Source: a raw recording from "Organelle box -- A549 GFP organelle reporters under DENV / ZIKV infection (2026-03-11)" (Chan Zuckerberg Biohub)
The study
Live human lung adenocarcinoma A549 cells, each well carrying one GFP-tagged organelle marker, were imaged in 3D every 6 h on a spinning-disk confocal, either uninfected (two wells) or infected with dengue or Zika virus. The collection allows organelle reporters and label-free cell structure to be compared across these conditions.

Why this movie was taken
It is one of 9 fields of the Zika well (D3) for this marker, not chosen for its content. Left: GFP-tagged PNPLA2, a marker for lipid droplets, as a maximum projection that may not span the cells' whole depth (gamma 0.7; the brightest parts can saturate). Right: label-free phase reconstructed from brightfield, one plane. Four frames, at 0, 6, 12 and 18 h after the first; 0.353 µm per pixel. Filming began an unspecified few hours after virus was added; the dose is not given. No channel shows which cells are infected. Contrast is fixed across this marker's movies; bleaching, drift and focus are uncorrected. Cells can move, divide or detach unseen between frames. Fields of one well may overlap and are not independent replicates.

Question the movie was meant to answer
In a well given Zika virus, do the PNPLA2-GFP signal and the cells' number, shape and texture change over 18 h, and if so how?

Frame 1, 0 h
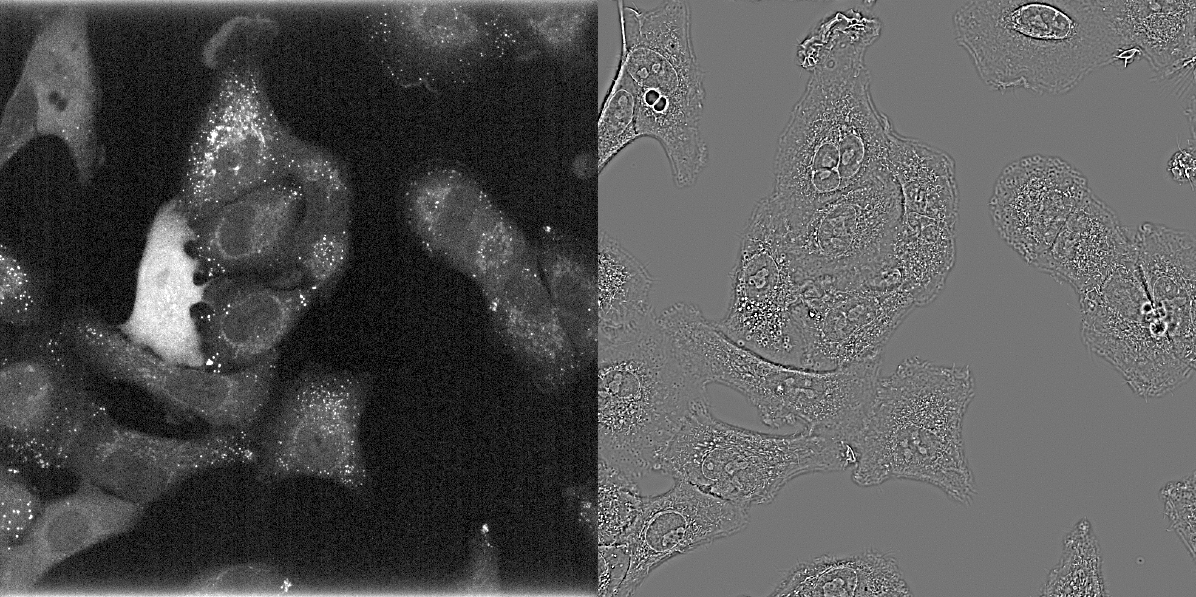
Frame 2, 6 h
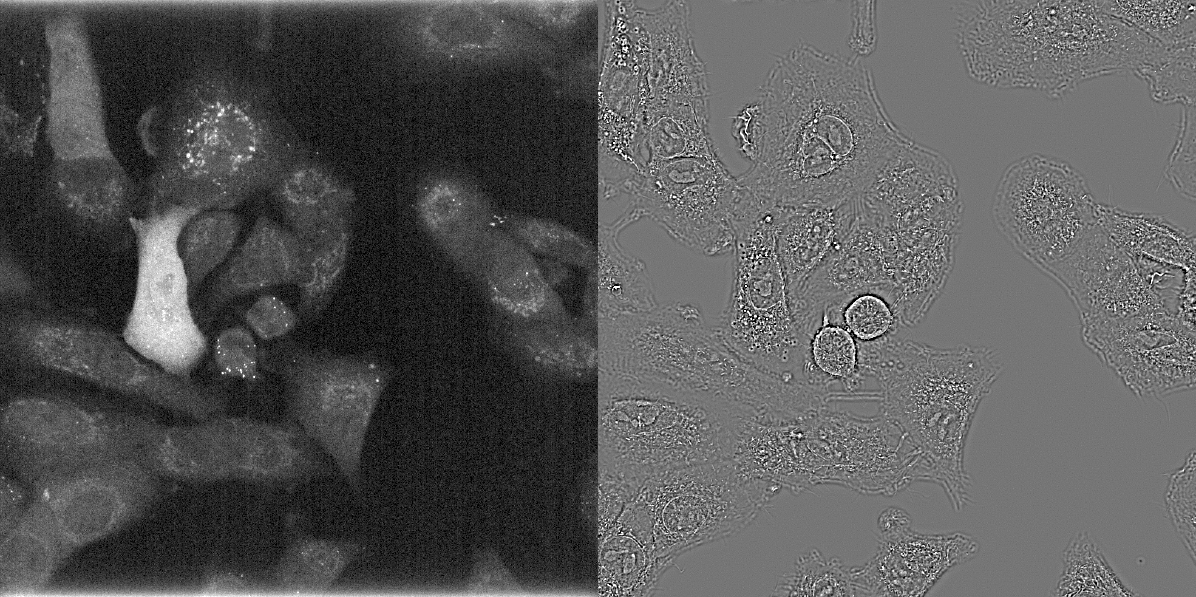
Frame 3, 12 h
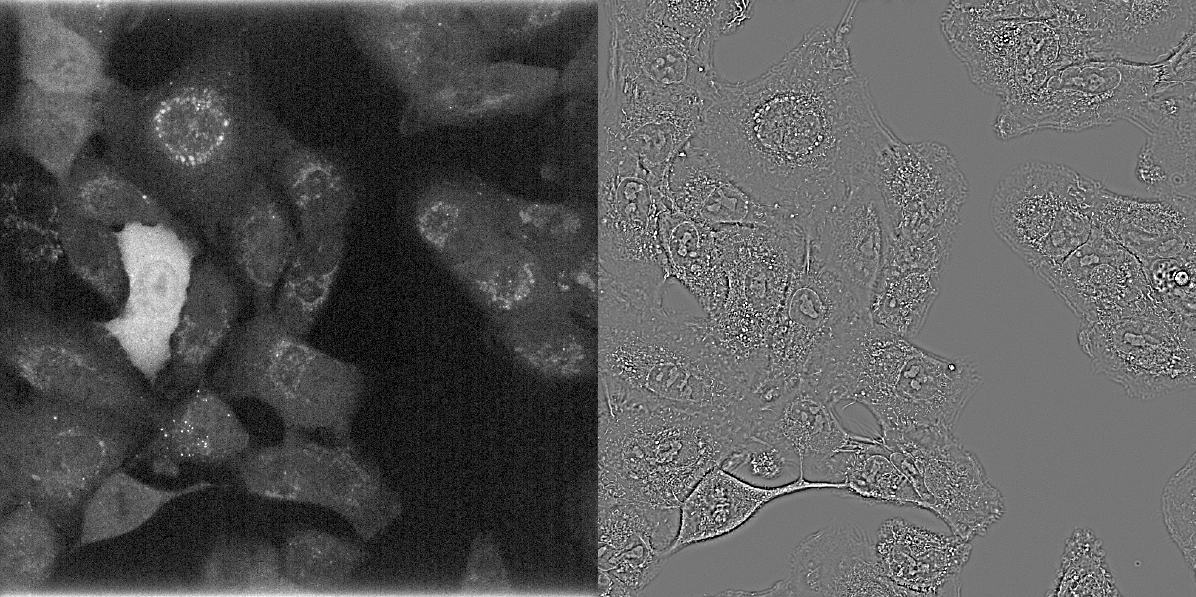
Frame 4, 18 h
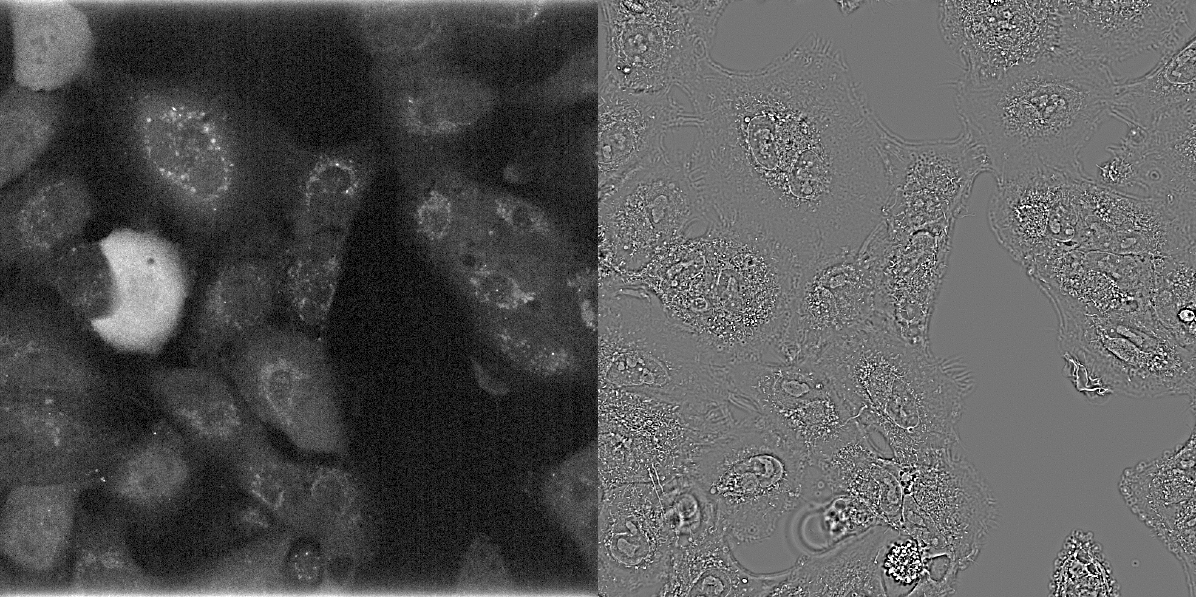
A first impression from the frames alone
Phase granules stay plentiful while PNPLA2 puncta disappear. Seen: by 6 h most cells have lost scattered PNPLA2 puncta, yet phase still shows abundant granules. At 12 and 18 h these are coarse around several nuclei, including a heavily granular area beside and over the high-expressing cell that has only weak PNPLA2 foci. In the multinucleate cell, granules and PNPLA2 foci coincide at 12 h, so some phase granules probably are droplets. Inference: the lipase may leave droplets that persist, rather than the droplets being consumed. This bears directly on the main ambiguity of the movie. Lysosomes or mitochondria could make similar granules, and phase is a single plane.

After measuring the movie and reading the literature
Label-free granules cannot report PNPLA2 droplet loss
In three Zika fields and one dengue field the spots of the fat-droplet enzyme PNPLA2 fade over 18 hours while label-free granules stay, but 89% of 2,278 granules had no bright PNPLA2 spot on them even at the start, so their staying does not show that droplets survive.

What cannot be settled comes first. No channel marks neutral lipid, granule identity or infection, and the GFP is a depth projection while phase is a single plane. That mismatch could lower the overlap by itself: spots above or below the phase plane have no visible granule. It is less able to make a granule lack a spot, though the projection may not span the whole cell, and a PNPLA2-free droplet would look the same.

The first reader saw puncta fade and granules stay. Both hold. Bright PNPLA2 spots fell from 26.5 to 3.3 per 1000 µm² over 18 h, most by 6 h. They fell in 3 of 3 Zika fields and 1 of 1 dengue field, against losses of 28% and 21% in the 2 uninfected fields. Simulated blur and slight dimming explain only a minority. There is one well per virus.

The inference that lipase leaves surviving droplets is not supported, because the panels mostly do not show the same objects. At 0 h, when puncta are most numerous, 2,026 of 2,278 granules in six fields (89%) carry no bright PNPLA2 spot within 2 px, and 77% none within 4 px. In the main movie only 7% of 455 spots sit on a strong granule, 3% by chance. Losing every matched granule would lower the count by about 7%, within its frame-to-frame swing. Granule persistence is thus nearly uninformative about droplet fate.

Of the two cells offered as examples, the high expressor was already coarsely granular at 0 h and became less so, with no clear puncta to lose. The multinucleate cell does show overlap at 12 h (38% of 34 spots, 15% by chance), but little at 0 h (7% of 99, 4% by chance), so phase sees some large droplets and misses small ones.

Several measurements go against me. Overlap exceeds chance in 24 of 24 field-times. Surviving spots coincide more with granules in 4 of 4 infected fields and 0 of 2 uninfected. Raw granule counts fell in both uninfected fields (27.4 to 19.1, 28.9 to 16.7) but held or rose in the infected ones. The last pattern disappears after contrast normalisation, so I do not build on it, but it keeps the lipase-release idea alive at 13-15%.

I put the mixed, mostly non-PNPLA2 granule reading at about 75%. Holotomography supports mitochondria and droplets both giving contrast; the identity here is inferred. The nearest opened paper, PMC7381349, reports fewer dye-stained droplets in Zika-infected Huh-7, while other cell types gain droplets. Consumption is the ordinary reading of the puncta loss and remains untested here. The record reports none of this.

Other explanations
1. The lipase leaves droplets that persist (first reader), about 15%. For: granules remain, and raw granule density held or rose in infected fields while falling in 2 of 2 uninfected. Against: no single droplet was seen to lose GFP and keep its granule (0 tracked; 6 h gaps prevent it); the high expressor had no clear puncta from the start; the trend is not robust to contrast normalisation. A PNPLA2-free droplet would itself count as an unmatched granule, so the 89% does not exclude lipase-free droplets present from 0 h.
2. Droplets consumed, phase too insensitive to show it: about 55-60% as cause of puncta loss, by literature (PMC7381349), not by this movie. Compatible with the claim above.
3. Bleaching or focus as main cause of puncta loss, 5-10%: cytosolic GFP changes little, simulated blur is insufficient, uninfected wells keep most puncta. Spot width did rise in all 4 infected fields and fall in both uninfected ones, so a focus difference contributes possibly.
4. Well or clone effect, 15-20%: one well per virus. Against: both virus wells agree and both uninfected wells agree.
5. Fusion or clustering of droplets into fewer larger foci: 99 to 29 spots in 1 multinucleate cell; not shown generally.
Causes 1-5 are not exclusive.

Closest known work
Nearest opened: PMC7381349, Zika in Huh-7 at 24 h lowers LipidTox droplet number per cell, trend to lower volume. Same: loss of a droplet signal under Zika. Differs: neutral-lipid dye, fixed and infection-scored cells, liver line, no phase. Left as new here: only that PNPLA2-GFP puncta fall in live A549 in Zika and dengue wells, and that phase granules do not report it.
PMC11051834 (opened): review table with Zika/dengue droplet decreases (Huh-7.5, HeLa, astrocytes, HepG2) and increases (neural, placental, monocytes); no A549 entry in the passage returned.
PMC6922317 (opened): holotomography; droplets and mitochondria both give refractive-index signal. Differs: 3D, dye-validated, no virus.
PMC7316345 (opened): tagged ATGL is mostly cytoplasmic and on droplets; with ABHD5 co-expressed, few droplets remain and the proteins are mostly dispersed. Differs: HCV context.
PMC11377701 (opened): SOAT1/DGAT in Zika; passages read do not address PNPLA2 localisation.
PMC11166935 (abstract only): label-free holotomography of droplets and mitochondria in SARS-CoV-2.
PMC9992922 (abstract only): Zika raises droplets in neural cells and lowers lipolysis-associated proteins.

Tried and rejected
A first relative-contrast puncta detector gave erratic counts and a low threshold counted shot noise; replaced. The first implanted-bead test used faint beads (23 of 200 net gain), repeated brighter (153 of 200). My earlier statement that granule density shows no condition-specific trend was wrong for raw counts and is withdrawn; contrast-normalised counts were then run: main 65.8 to 78.5, ZIKV_8 89.2 to 65.1, ZIKV_2 72.8 to 77.1, dengue 54.0 to 51.8, uninfected 66.8 to 68.3 and 63.5 to 67.8. Panel misregistration: correlation peaks within about 3 px; correcting for it or widening tolerance to 4 px leaves most granules unmatched. Cells were not segmented individually and granules not tracked.

